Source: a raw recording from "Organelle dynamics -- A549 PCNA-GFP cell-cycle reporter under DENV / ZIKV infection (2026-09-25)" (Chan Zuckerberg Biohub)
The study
Live A549 human lung adenocarcinoma cells, endogenously tagged with PCNA-GFP, were left uninfected or infected with Dengue or Zika virus at MOI 5 (70,000 cells seeded per well) and imaged in 3D on the mantis correlative label-free and light-sheet microscope. There are 33 fields for each of the three conditions.

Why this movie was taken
It is one field of the Dengue condition (MOI 5), part of a collection following organelle and cell-cycle markers during infection; it was not chosen for what it shows. Left panel: fluorescence, white = PCNA, a reporter of DNA replication foci in S phase. Right panel: label-free phase of the same field, one plane. No channel reports which cells are infected. 91 frames, 30 min apart, 3 to 48 h after infection; 0.227 µm per pixel. Virus was added before filming began. The fluorescence is a projection that may not span the cells' whole depth, shown at gamma 0.55 with fixed contrast; the brightest parts can saturate. Bleaching, drift and focus are uncorrected. Fields of one well can overlap, so they are not independent replicates.

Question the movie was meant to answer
How, if at all, do the PCNA signal, cell-cycle progress and cell appearance change over time in a culture exposed to Dengue virus?

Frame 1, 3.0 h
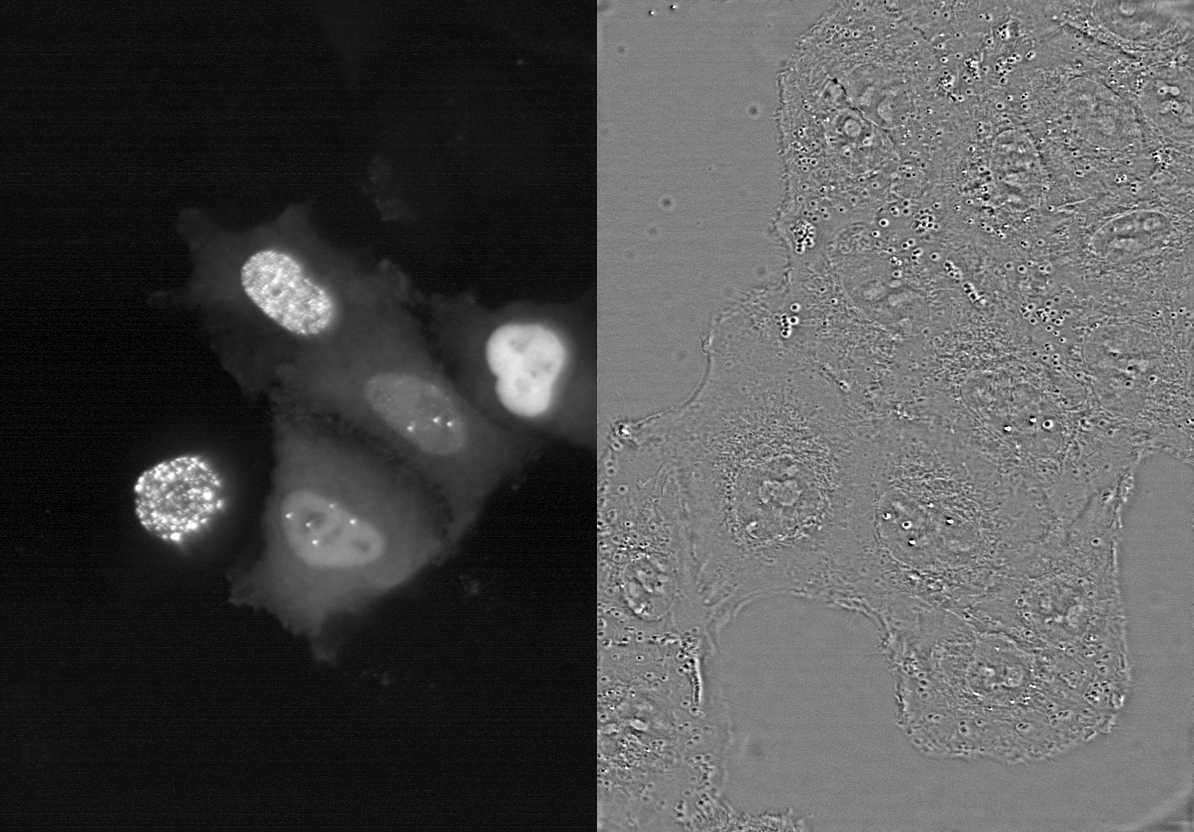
A549 cells, a lung adenocarcinoma line, grow here as a spread epithelial island with free edges. PCNA is the sliding clamp that tethers DNA polymerases to replicating DNA. It is diffuse in G1 and G2, and in S phase it gathers into foci that typically go from many and fine to fewer and larger. Dengue is an RNA virus that copies its genome on ER-derived membranes, so it does not need host S phase, but it could still disturb the cycle through stress, interferon or death signalling. At 3 h, infected cells would probably be at entry and first translation, and nothing here identifies them.

The culture looks healthy and unsynchronised. Only five of the roughly dozen or more cells show clear nuclear PCNA, so the reporter covers a subset. One nucleus is packed with fine foci, fitting early to mid S, and another carries coarse foci over a dark nucleoplasm and cytoplasm, suggesting mid to late S with most of its PCNA on chromatin. Two hold diffuse PCNA with three to five bright spots that each sit on a refractile body in phase, so the spots are probably inclusions or glowing granules, not replication foci, and these cells fit G1 or G2. The brightest is nearly uniform outside its nucleoli, so G1 or G2, though near-saturation could hide fine foci. Phase shows flat cells with intact nucleoli and refractile granules, probably lipid droplets or vesicles, and no rounding or blebbing.

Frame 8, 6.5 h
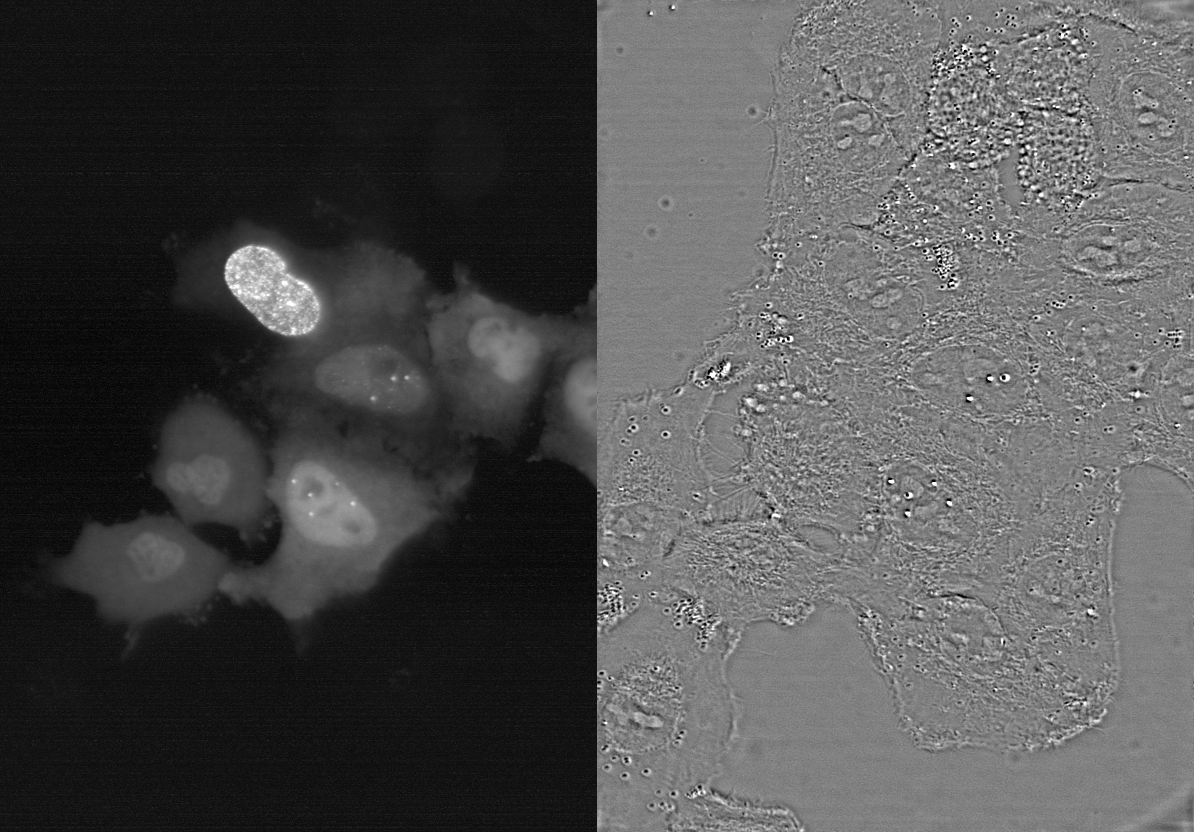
The culture is still cycling: four cells divide in 3.5 h, two carrying the reporter and two in which it is scarcely detectable. The coarse-focus cell concentrates PCNA into fewer, larger foci by 3.5 h. At 4.0 h nearly all of it is diffuse, as the clamps unload when replication ends. About two hours of G2 follow, then the cell rounds up at 6.0 h on retraction fibres, its PCNA spread through the cell and excluded from a faint chromosome plate. By 6.5 h two daughters have flattened, with dimmer nuclei and much cytoplasmic PCNA, probably from mixing at envelope breakdown and incomplete re-import. The brightest nucleus was in G2, since it is at metaphase by 4.0 h. The fine-focus nucleus stays in S phase.

The two nuclei with a few bright spots do not progress. Their spots keep the same pattern over refractile bodies and only dim, by roughly a quarter to a third, as bleaching granules or inclusions would. The newly divided, crowded cells look granular, which need not be viral. Dengue exposure has not stopped mitosis here, though infection status is unknown.

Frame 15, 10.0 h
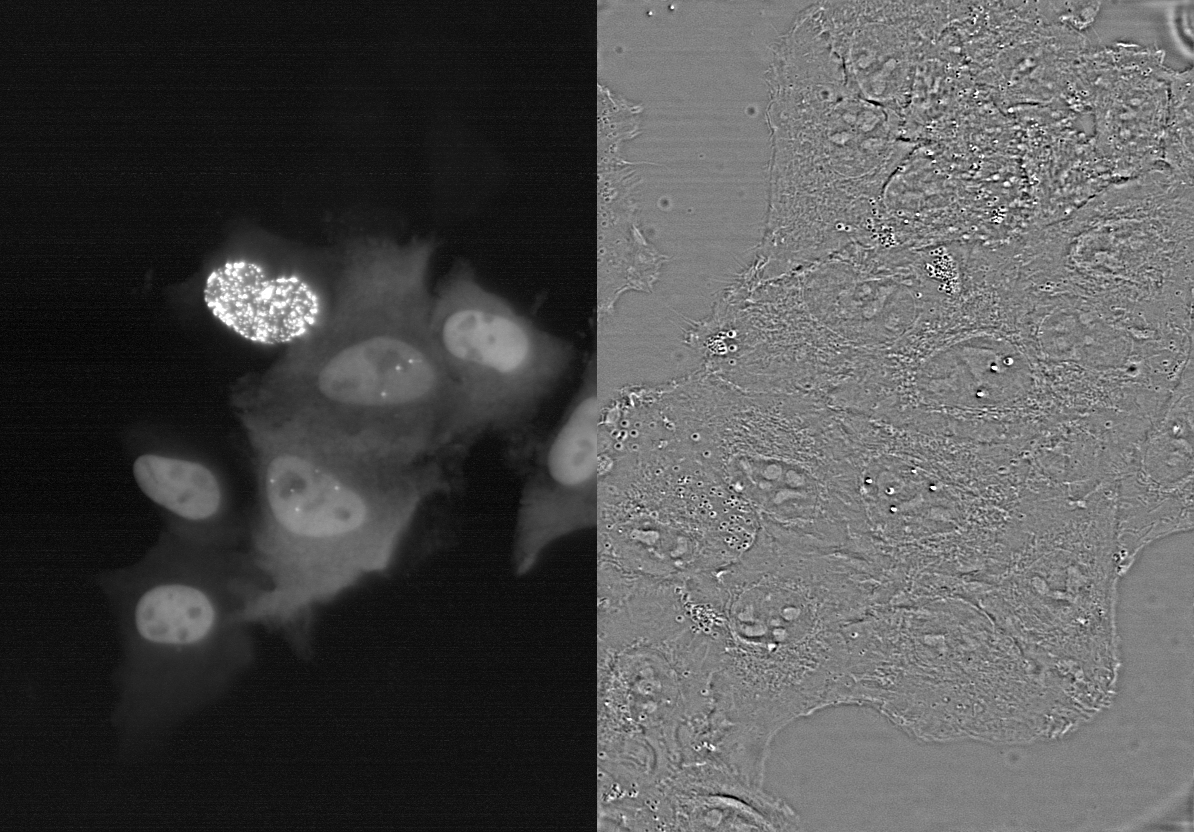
The S-phase nucleus is moving through its replication programme. Its PCNA stays finely punctate until about 8 h, then gathers into fewer, coarser, brighter foci, most clearly by 9.5 to 10 h, over a darker nucleoplasm. This fits a shift from early or mid S toward late-replicating heterochromatin, after at least 7 h of replication. The brightest foci may saturate, so I would not read their brightness as PCNA amount.

The newborn daughters rebuild G1 nuclei. PCNA brightens in the nucleus and fades from the cytoplasm, quickly from 6.5 to 7.5 h and then slowly, while rounded nucleoli reappear as dark holes. This supports re-import after mitosis, and none of them shows replication foci yet. In the two neighbours with fixed bright spots, the spots have lost about half or more of their contrast since 3 h while the nuclear PCNA around them has not dimmed, which supports bleaching inclusions.

Mitosis continues among scarcely labelled cells: one at the upper border of the view rounds on retraction fibres at 9.0 h, and by 9.5 h a new cell border runs through its place. The crowded granular cells flatten and become less granular, so that look was probably at least partly post-mitotic. Nothing here points to a Dengue effect.

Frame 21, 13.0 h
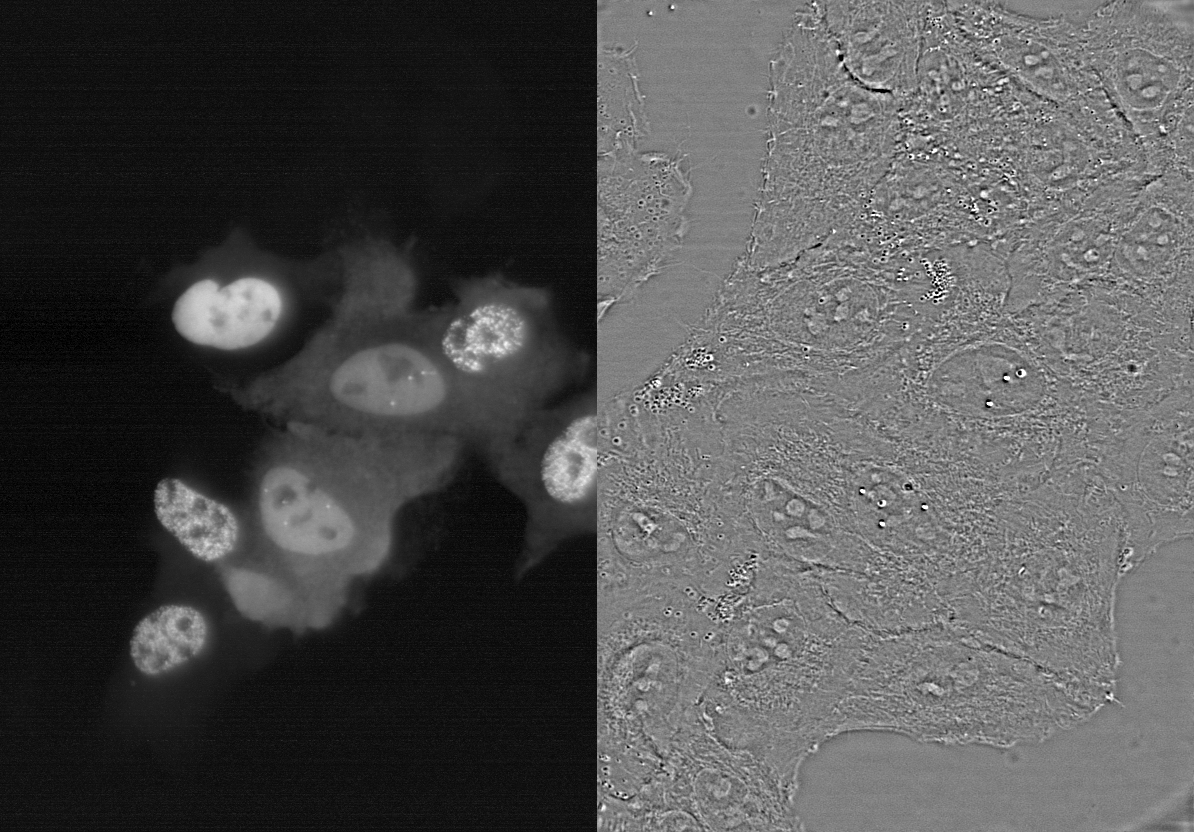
The culture moves through both borders of S phase. The long-replicating nucleus finishes: its PCNA foci thin to a few large ones over a rising diffuse pool at 11.0 h, and are gone by 11.5 h, as clamps unload and the cell enters G2. Its S phase therefore lasted at least 8 h.

Three of the newborn daughters start replicating at about 10.5 to 11.0 h, and the fourth at 12.5 h. Their diffuse PCNA gathers into many small foci sparing the nucleoli, as origin firing loads clamps onto DNA. That puts their G1 at roughly 4 to 8 h, so they passed the G1/S checkpoint in virus-exposed culture.

The two cells with fixed spots still show neither replication foci nor mitosis after 10 h; they could be in a long G1 or G2, or arrested. One pulls its cytoplasm into a smooth lobe, probably edge retraction. Among the crowded cells, a scarcely labelled one probably divides, contracting at 10.5 h and leaving paired nuclei. No cytopathic change is evident.

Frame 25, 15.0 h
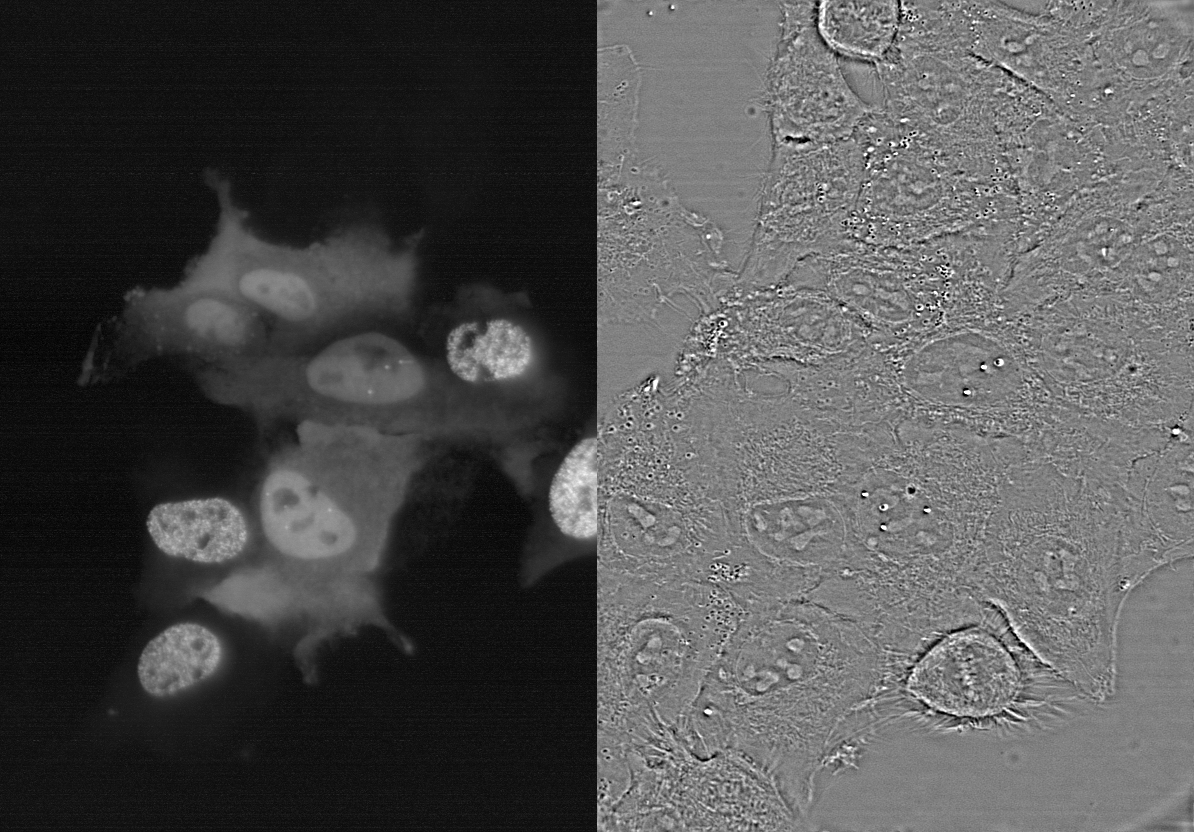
The long-replicating cell now divides, completing S, G2 and M in virus-exposed culture. Its PCNA spills from nucleus to cytoplasm by 13.5 h as the envelope breaks down, about 2 h after its foci vanished, matching the earlier cell's G2. By 14.0 h it has split into two daughters with blebbed surfaces. They flatten within 30 min, so the blebs are probably cytokinetic cortical contractions and not apoptosis. PCNA gathers in their reforming nuclei by 15.0 h, with much still cytoplasmic.

Scarcely labelled cells divide too: one near the top free edge rounds at 14.0 h and is a round pair by 14.5 h. At 15.0 h another, at the lower free edge, shows a chromosome plate within retraction fibres, and a third has rounded nearby the first pair, probably entering mitosis.

The four earlier daughters keep many small foci, consistent with early to mid S. The fixed-spot cells remain outside S phase and mitosis, though one's smooth lobe now extends ragged protrusions, so it is still motile. No Dengue effect is apparent.

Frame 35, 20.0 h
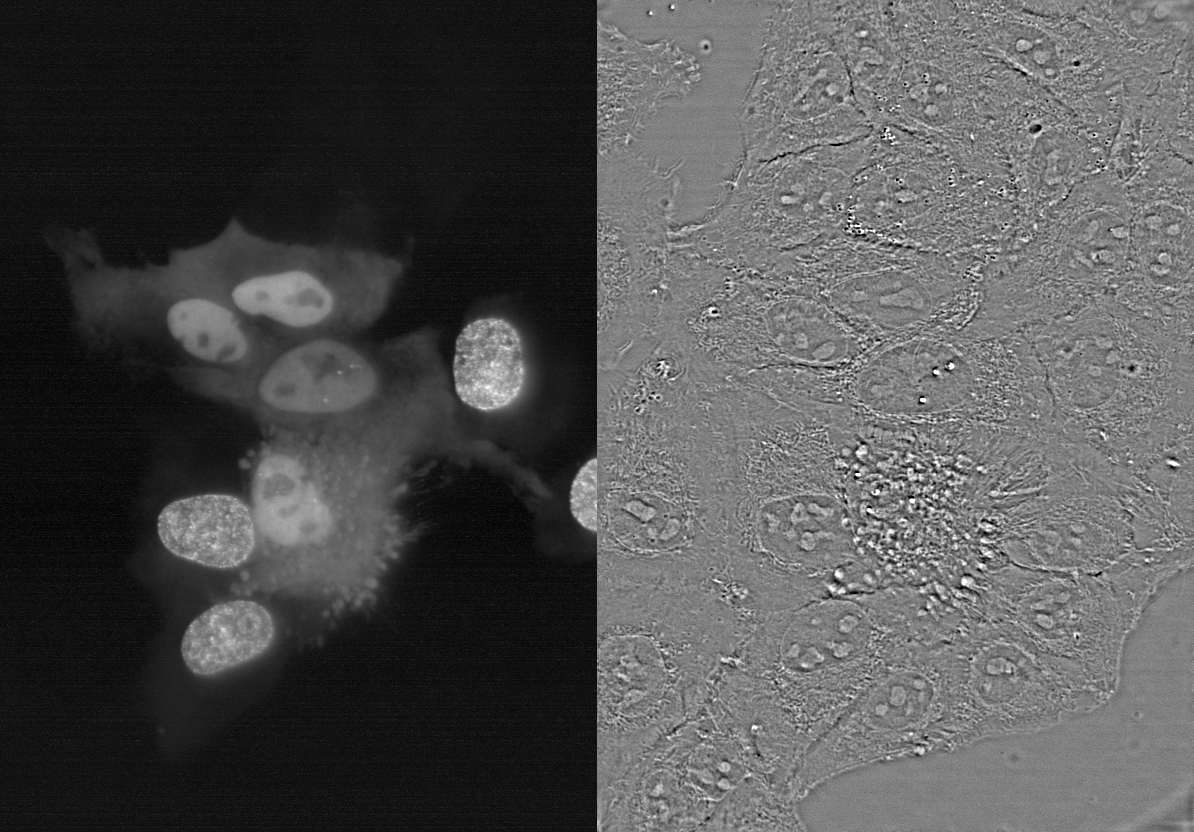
One of the two fixed-spot cells, which neither replicated nor divided in 17 h of filming, abruptly begins what is probably apoptosis. It is still spread at 19.0 h, but by 20.0 h its margin has retracted into fibres and its surface is covered in blebs. Its nucleus still holds diffuse PCNA around nucleoli, so the envelope probably remains closed, which argues against mitosis. Actomyosin contraction, often caspase-driven, would produce such blebbing; recovery or another death route remains possible. Dengue could be the trigger, but so could the cell's earlier abnormal state. Its fixed-spot neighbour is unchanged.

The rest of the culture keeps cycling. The 14 h daughters steadily regain nuclear PCNA while their cytoplasm dims, without foci, fitting G1. The older daughters remain in S phase; the upper one's foci coarsen and brighten, suggesting later S. The metaphase cell's daughters are flat by 16.0 h, and another scarcely labelled cell divides at 18.5 h.

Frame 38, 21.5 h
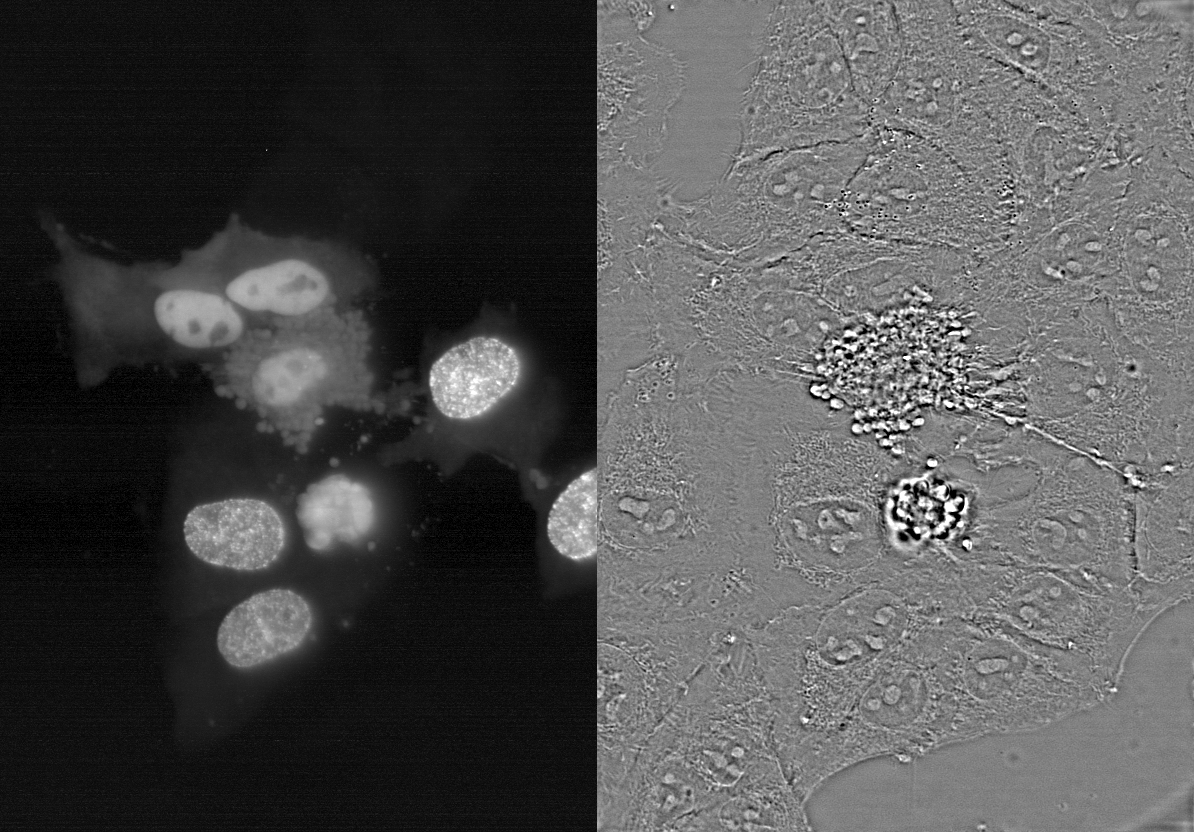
The first dying cell completes its collapse, and its fixed-spot neighbour now follows the same course. The first cell tears free of its adhesions by 20.5 h, leaving PCNA-bearing fragments behind. By 21.0 h it is a compact, blebbed ball in which no nuclear border can be made out, though overlap in the rounded cell could hide one. It still holds its PCNA-GFP at 21.5 h, so its membrane has probably not ruptured, which favours apoptosis over lytic death.

The neighbour stays spread until 21.0 h. Within 30 min it contracts into blebs and retraction fibres, and its nucleus shrinks and brightens, probably by condensation and concentration of PCNA. That makes mitosis unlikely. These were the two reporter cells that never cycled, so shared damage or arrest may have primed them; Dengue or signals from the first cell are also possible.

The other labelled cells seem spared: four nuclei remain in S phase, the upper one with brighter, coarser foci, while the 14 h daughters' diffuse nuclear PCNA strengthens, fitting G1.

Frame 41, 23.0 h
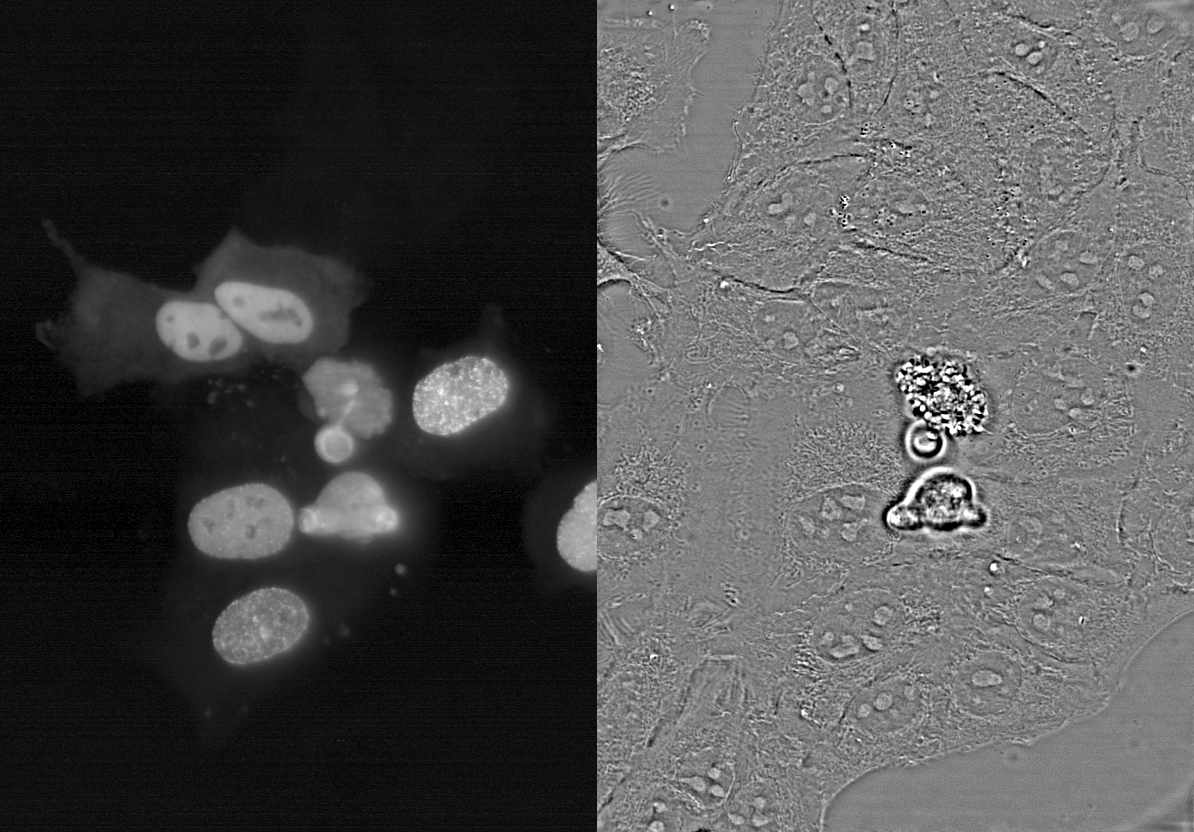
Two of the four older daughters are finishing S phase while their dying neighbours break down. The lower-left labelled nucleus still carries many PCNA foci at 22.0 h, but by 22.5 h only a few fine ones remain in a diffuse pool, and by 23.0 h its nucleoli stand out as dark holes. The nucleus at the field edge also becomes smoother. The clamps are probably unloading as both approach G2, after about 10 to 12 h of replication. The other two keep foci, so these cells have drifted out of step. The 14 h daughters remain diffuse, consistent with G1.

The second dying cell collapses by 22.0 h. Its PCNA forms a rim around a paler centre at 22.5 h, probably because condensing chromatin reorganises the nucleus; by 23.0 h a smooth, rimmed sphere has budded out. The first cell exchanges small blebs for large lobes, suggesting a weakening cortex. Both retain PCNA-GFP, so gross rupture is unlikely, and apoptosis remains favoured. Dengue's role remains unknown.

